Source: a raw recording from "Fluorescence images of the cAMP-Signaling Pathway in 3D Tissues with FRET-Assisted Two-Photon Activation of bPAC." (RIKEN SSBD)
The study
The authors fuse the light-activated adenylyl cyclase bPAC to mTFP1, a two-photon antenna that passes energy to bPAC by FRET (2pabPAC), to aim cAMP production at chosen cells in 3D tissue. PKA activity is read with the FRET sensor Booster-PKA.

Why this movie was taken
It is one of several controls without 2pabPAC, to compare with cysts carrying it. A live 3D cyst of MDCK dog kidney cells is imaged by two-photon at 1040 nm; mean of 5 central z planes, 2 µm apart, 0.166 µm/pixel. Left: sensor brightness. Right: smoothed acceptor/donor ratio over the baseline median, shaded by brightness, blue 0.80 to red 1.35 or more; higher means more PKA activity (channel identity inferred). Frames 1-5: baseline, 0-80 s; frames 7-26: after local two-photon stimulation, 163-544 s; frames 28-37: after whole-field one-photon light (blue, inferred), 586-766 s; every 20 s within runs. Black frames 6 and 27 mark pauses, when light was presumably given; exact times, doses and targets are unknown. No motion or bleaching correction, so bleaching can slowly shift the ratio.

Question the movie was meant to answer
Without 2pabPAC, does the PKA sensor ratio change after either light stimulus, and if so where and when?

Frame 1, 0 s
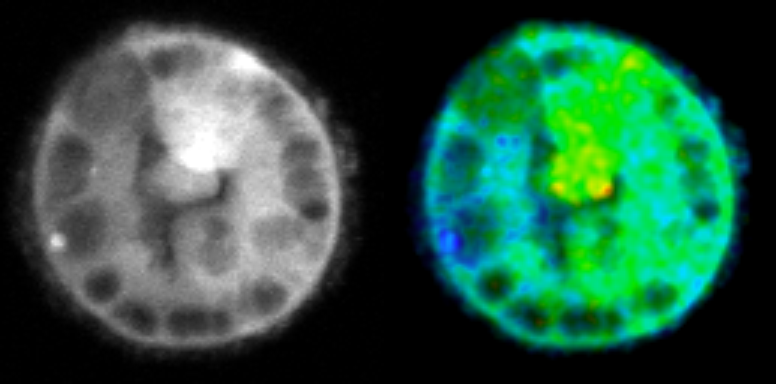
This cyst is a hollow ball of MDCK kidney epithelial cells, with basal surfaces facing outward and apical surfaces facing a narrow, branched central lumen, the dark cleft here. The sensor fills the cytoplasm and leaves dark ovals near the periphery, most likely nuclei, which fits the "NES" (nuclear export signal) in the file name. Cells differ in expression: one bright cell or small group bulges toward the lumen, next to a dim cell at the outer edge.

In these cells, receptors coupled to Gs normally activate adenylyl cyclase. The resulting cAMP frees PKA catalytic subunits, and phosphodiesterases and phosphatases reverse the signal. In MDCK cysts, cAMP is known to drive fluid secretion into the lumen. PKA phosphorylation folds Booster-PKA and raises its FRET ratio. Without 2pabPAC, neither light stimulus should make cAMP, so this cyst tests whether light alone alters PKA or the sensor.

The cyst is at rest, with most cytoplasm near the baseline median. The bright cells read higher, most strongly at their luminal end, and cells on the opposite flank read lower. This mosaic precedes any stimulus, so it may be real variation in basal PKA or an expression and background effect; one frame cannot tell. Later changes must be judged against each cell's own starting level.

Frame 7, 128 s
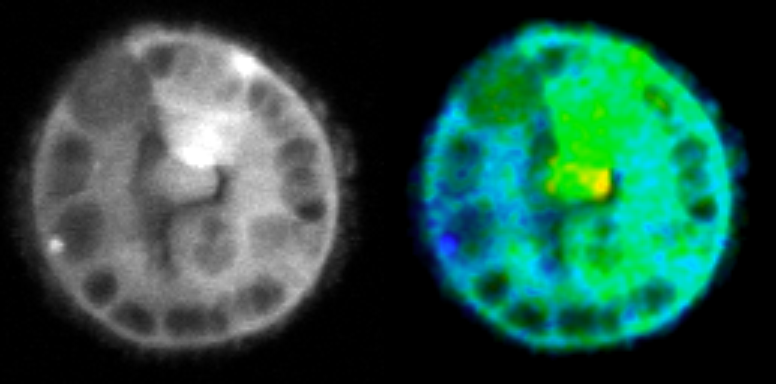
This cyst shows no PKA activation in its first image after the local two-photon stimulus (frame 7, about 163 s on the experiment's timeline). That is the expected result if these cells lack a light-driven cyclase, although a slower response is not yet excluded.

The Booster-PKA ratio has instead drifted down by about 2% of its starting value in the cytoplasm as a whole, while the sensor has dimmed by about 5%. Nearly all of the ratio fall came during the baseline, so the stimulus did not start it. It barely continued across the unimaged pause of about 80 s, as expected if each scan bleaches the sensor, with the acceptor probably losing more than the donor; a steady fall in basal PKA activity should have carried on through the pause. A small light effect cancelling the drift cannot be excluded. Nuclei beside the bright cells have also become clearer, so the cells have probably shifted slightly through the imaged planes.

The mosaic persists: the luminal end of the bright cells stays highest, its patches changing no more than between baseline frames, and the opposite flank stays low. These differences are therefore stable over minutes rather than brief PKA pulses, but their cause remains open.

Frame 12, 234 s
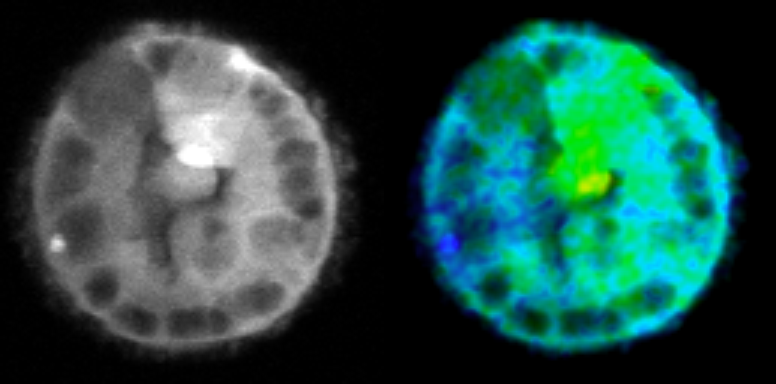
PKA stays unactivated in this cyst through about 100 s of imaging after the local two-photon stimulus (frame 12, roughly 263 s on the experiment's timeline). No cell or neighbouring group shows a sustained rise above its own starting level, and no rise spreads from any point. A response delayed by a minute or so, left open earlier, is now unlikely, as expected if these cells cannot make cAMP in response to light.

The Booster-PKA ratio instead keeps sliding, by about 2% in this interval, while the sensor dims by a further 5-6% across the whole cyst. High- and low-ratio cells fall together. Dimming everywhere alongside the ratio shows that fluorophores are being bleached, which explains the slide better than a local signalling event would, though a cyst-wide fall in basal PKA activity could still add to it.

The luminal end of the bright cells flickers between frames and ends slightly lower, but remains the highest region. Their brightest zone shrinks toward the lumen, as expected when the sensor bleaches below the display's upper limit, rather than from any redistribution of sensor. The lumen and cell layer otherwise look unchanged.

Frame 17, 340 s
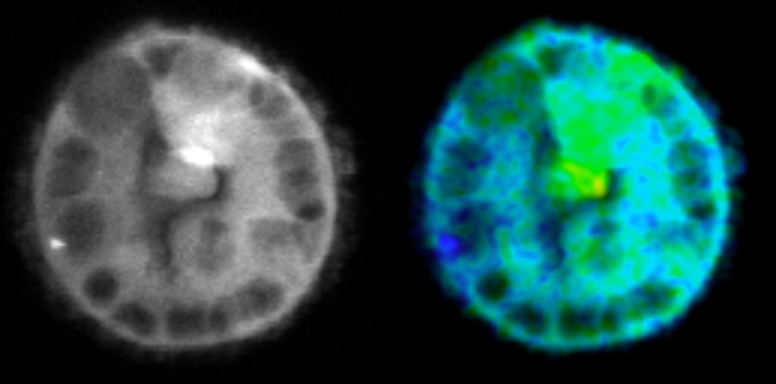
PKA still does not activate in this cyst about 200 s after the first image following local stimulation (frame 17, roughly 363 s on the experiment's timeline). No cell or neighbouring group shows a sustained rise, and nothing spreads between cells, so even a slow response to the two-photon light now looks unlikely.

The Booster-PKA ratio slips a little further in the bright cells, the flank beside them and the dim outer cell. It falls most in the bright cell bodies, by about 0.02-0.03, whereas the opposite flank fluctuates without a clear further fall. High-ratio cells are therefore sliding toward low-ratio ones, and the mosaic is slowly flattening. The sensor has now dimmed by about 15% since the start in bright and dim cells alike, so bleaching still probably explains much of the drift. Small focal shifts or unequal basal PKA activity could account for its unevenness.

The bright cells' luminal end keeps the highest ratio, its patches moving from frame to frame with little trend beyond the general slide. The lumen has not clearly widened, so there is no visible sign of cAMP-driven secretion.

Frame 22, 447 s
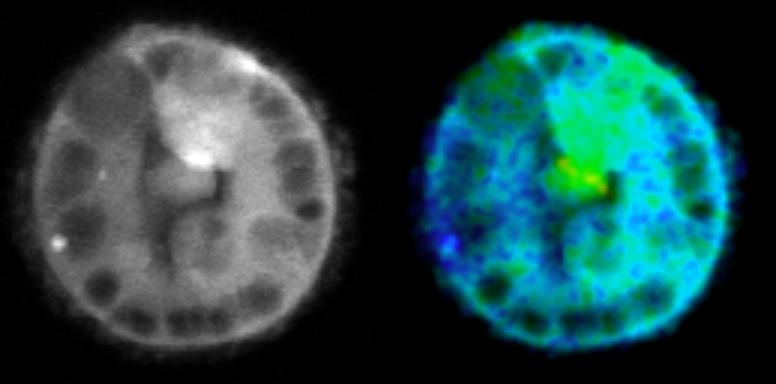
PKA remains unactivated in this cyst about 300 s after the first image following local stimulation (frame 22, roughly 463 s on the experiment's timeline). The luminal end of the bright cells shows small high-ratio patches in the last two frames, but it dipped just before, and the patches move along its edge beside the lumen. They do not spread into the cell body or neighbours, so they are more likely ratio noise or slight movement than PKA firing.

The Booster-PKA ratio falls again in the opposite flank, after fluctuating there earlier, and by a similar 0.01-0.02 in the bright cell bodies and the cytoplasm beside them. The slide is thus cyst-wide, and it is slower than at first although the sensor keeps dimming. Acceptor bleaching remains the likeliest cause, and the slowing would fit donor and acceptor now bleaching at more nearly equal rates. A modest fall in basal PKA that is levelling off cannot be excluded.

The lumen has not clearly expanded, so there is still no visible sign of cAMP-driven secretion.

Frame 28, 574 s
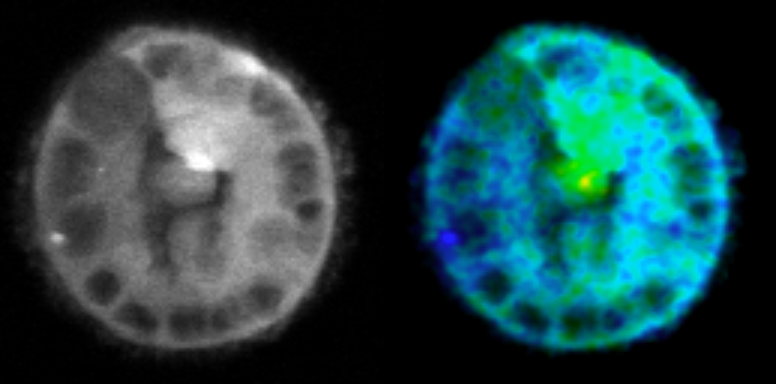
PKA does not visibly activate in this cyst in its first image after the whole-field light, inferred to be blue (frame 28, about 586 s on the experiment's timeline). The preceding local-stimulation run had also ended at about 544 s without a sustained, spreading rise. Across the whole-field light, the cytoplasm shows neither a cyst-wide Booster-PKA ratio step nor an abrupt loss of sensor brightness, so the light has caused no obvious immediate activation or sensor damage. Booster was built with red-shifted fluorophores that absorb little blue light, which fits. One image cannot exclude a slower response.

The compact high-ratio patch at the bright cells' luminal end sits where patches came and went before the light, so it is probably ratio noise or slight movement. The bright cell bodies read slightly lower and patchier, while the opposite flank stays low without a clear further fall. Bleaching and small focal shifts still explain this best. The lumen has not clearly widened.

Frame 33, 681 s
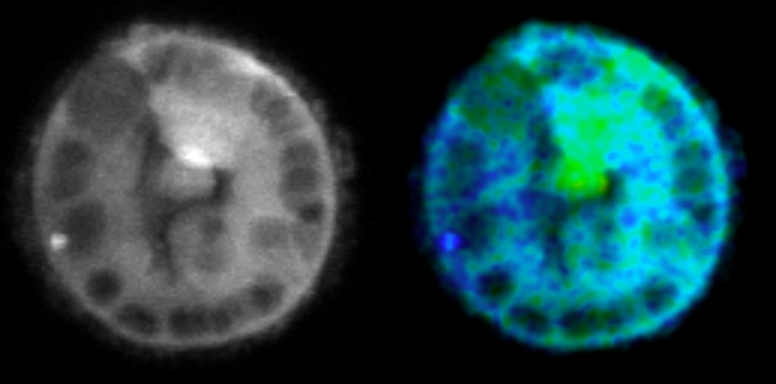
PKA stays unactivated in this cyst about 100 s after its first image following the whole-field light (frame 33, roughly 686 s on the experiment's timeline). Neither the cyst as a whole nor any single cell shows a sustained rise in the Booster-PKA ratio, so the slower response left open earlier is now unlikely. This is expected if the cells lack a light-driven cyclase. However, no cAMP-raising drug is given here, so the movie alone does not prove that the sensor could have responded.

The bright cells' luminal end repeatedly shows a small high-ratio patch beside the lumen, but the patch peaks and shrinks without spreading. It hugs an edge where sensor signal drops steeply, so slight movement or ratio noise explains it better than local PKA activity.

The downward drift has almost levelled off: the cyst as a whole loses only about 0.5% of its starting ratio in this interval, and single cells mostly fluctuate. The sensor nevertheless dims by a further 3%, so donor and acceptor are probably bleaching at nearly equal rates by now, or any fall in basal PKA has settled. The lumen has not clearly widened.

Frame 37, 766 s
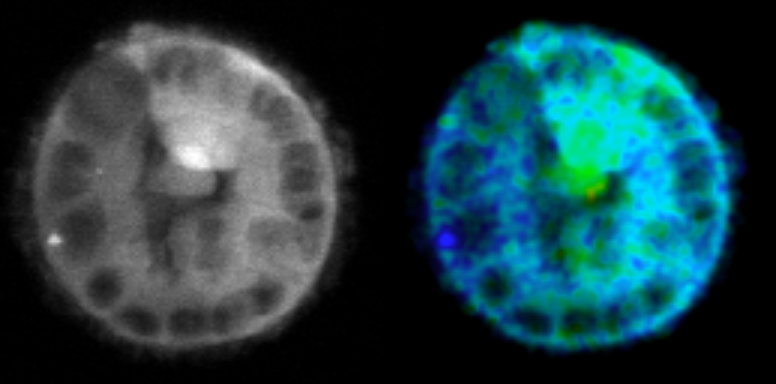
PKA remains unactivated in this cyst to the end of the recording, 180 s after the first image following the whole-field light. No cell shows a sustained rise in the Booster-PKA ratio, and nothing spreads between cells. The small patch at the bright cells' luminal end peaks, fades, then returns in the last frame as a tiny spot at the dim edge of the lumen. This repeats the earlier flicker, so ratio noise or slight movement remains likelier than local PKA firing.

The bright cell bodies and the dim outer cell end slightly lower and patchier. The sensor has lost nearly 30% of its starting brightness across the cyst, so bleaching accounts for the growing patchiness and probably for most of the drift, with small focal shifts adding to it. The lumen has not clearly widened.

In this cyst, then, neither light stimulus raises the ratio detectably. That supports attributing light-evoked rises in 2pabPAC cysts to the cyclase. This movie does not test whether its own sensor can respond, but in a 2pabPAC cyst of the same dataset the same reporter jumps by about 0.25 across all cells after whole-field light. Slow downward drift and a cell-to-cell mosaic that persists while flattening must be allowed for when comparing them.

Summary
In MDCK cells, adenylyl cyclase makes cAMP, which frees PKA's catalytic subunits. PKA phosphorylation then folds Booster-PKA and raises its FRET ratio, while phosphodiesterases and phosphatases reverse the signal. 2pabPAC would add a light-driven cyclase, but this cyst lacks it.

From 0 to 80 s the cyst rests with an uneven ratio: highest at the luminal end of a bright cell group, lowest in the opposite flank. After local two-photon stimulation (163-544 s), no cell activates PKA detectably. The ratio instead drifts down, continuing a decline begun during baseline and falling most in the high-ratio cells. After whole-field light (586-766 s), the ratio shows no clear step up and no slower sustained rise, and the drift nearly levels off. Over the whole recording the cytoplasmic ratio falls by about 8%. Small high-ratio patches flicker beside the lumen without spreading.

Bleaching probably explains most of the drift. The sensor dims by nearly 30%, and both changes slow or stop during the first pause, when the cyst is not scanned, rather than following elapsed time. Small focal shifts add to it, and a modest fall in basal PKA activity cannot be excluded. The lumen never clearly widens, so there is no visible sign of cAMP-driven secretion.

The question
No light-evoked rise in PKA activity is detectable in this cyst, anywhere or at any sampled time. Frames 7-26 show none after local stimulation, and frames 28-37 show none after whole-field light, compared with frames 1-5 and with the frames just before each light. The cyst-wide ratio changes by less than 0.01 across either pause. In a 2pabPAC cyst of the same dataset, three separate cells rise by about 0.2 after local stimulation and the whole cyst rises by about 0.25 after whole-field light, so responses of that size would have been plain here. Three other control cysts, like this one, only drift down.

The movie answers the question clearly for large or sustained rises. Downward drift could hide a small increase, and single-cell changes below about 0.07 are lost in noise. Responses during the unrecorded pauses that ended before imaging resumed would be missed. The local target is not marked, light delivery is inferred, and no cAMP-raising drug tests the sensor in this cyst.

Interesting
The cell-to-cell ratio mosaic persists but flattens, its spread falling by about a third, and it does not simply follow brightness: the dim outer cell starts near 1.04, above the brighter opposite flank at about 0.95. Cells may hold different basal PKA activity, though background could contribute and bleaching could compress the differences (moderate confidence in the pattern, low in its cause). A phosphorylation-dead sensor, PKA inhibition and forskolin would test this.

The highest ratio sits mainly in the dimmer luminal cap, just beyond the brightest cytoplasm. Apical PKA activity could be locally raised, but signal spilling from the bright neighbour or an edge effect is at least as likely (low confidence). An apical membrane marker, unaveraged planes and the dead sensor would help.

No spreading PKA wave appears. In confluent MDCK layers, a calcium transient in one cell can release prostaglandin E2 and activate PKA in about 100 neighbours for several minutes (PMC10945702). Neither light seems to trigger this here, which argues against a detectable wound-like side effect (moderate confidence). A calcium sensor would test it.

A bright spot near the basal edge of the low-ratio flank persists and reads at the bottom of the ratio scale. It may be a lysosome or sensor aggregate where the acceptor is damaged, or autofluorescence, rather than a low-PKA site (persistence fairly sure, identity speculative). Lysosome staining, spectral imaging and sensor-free cysts could distinguish these.

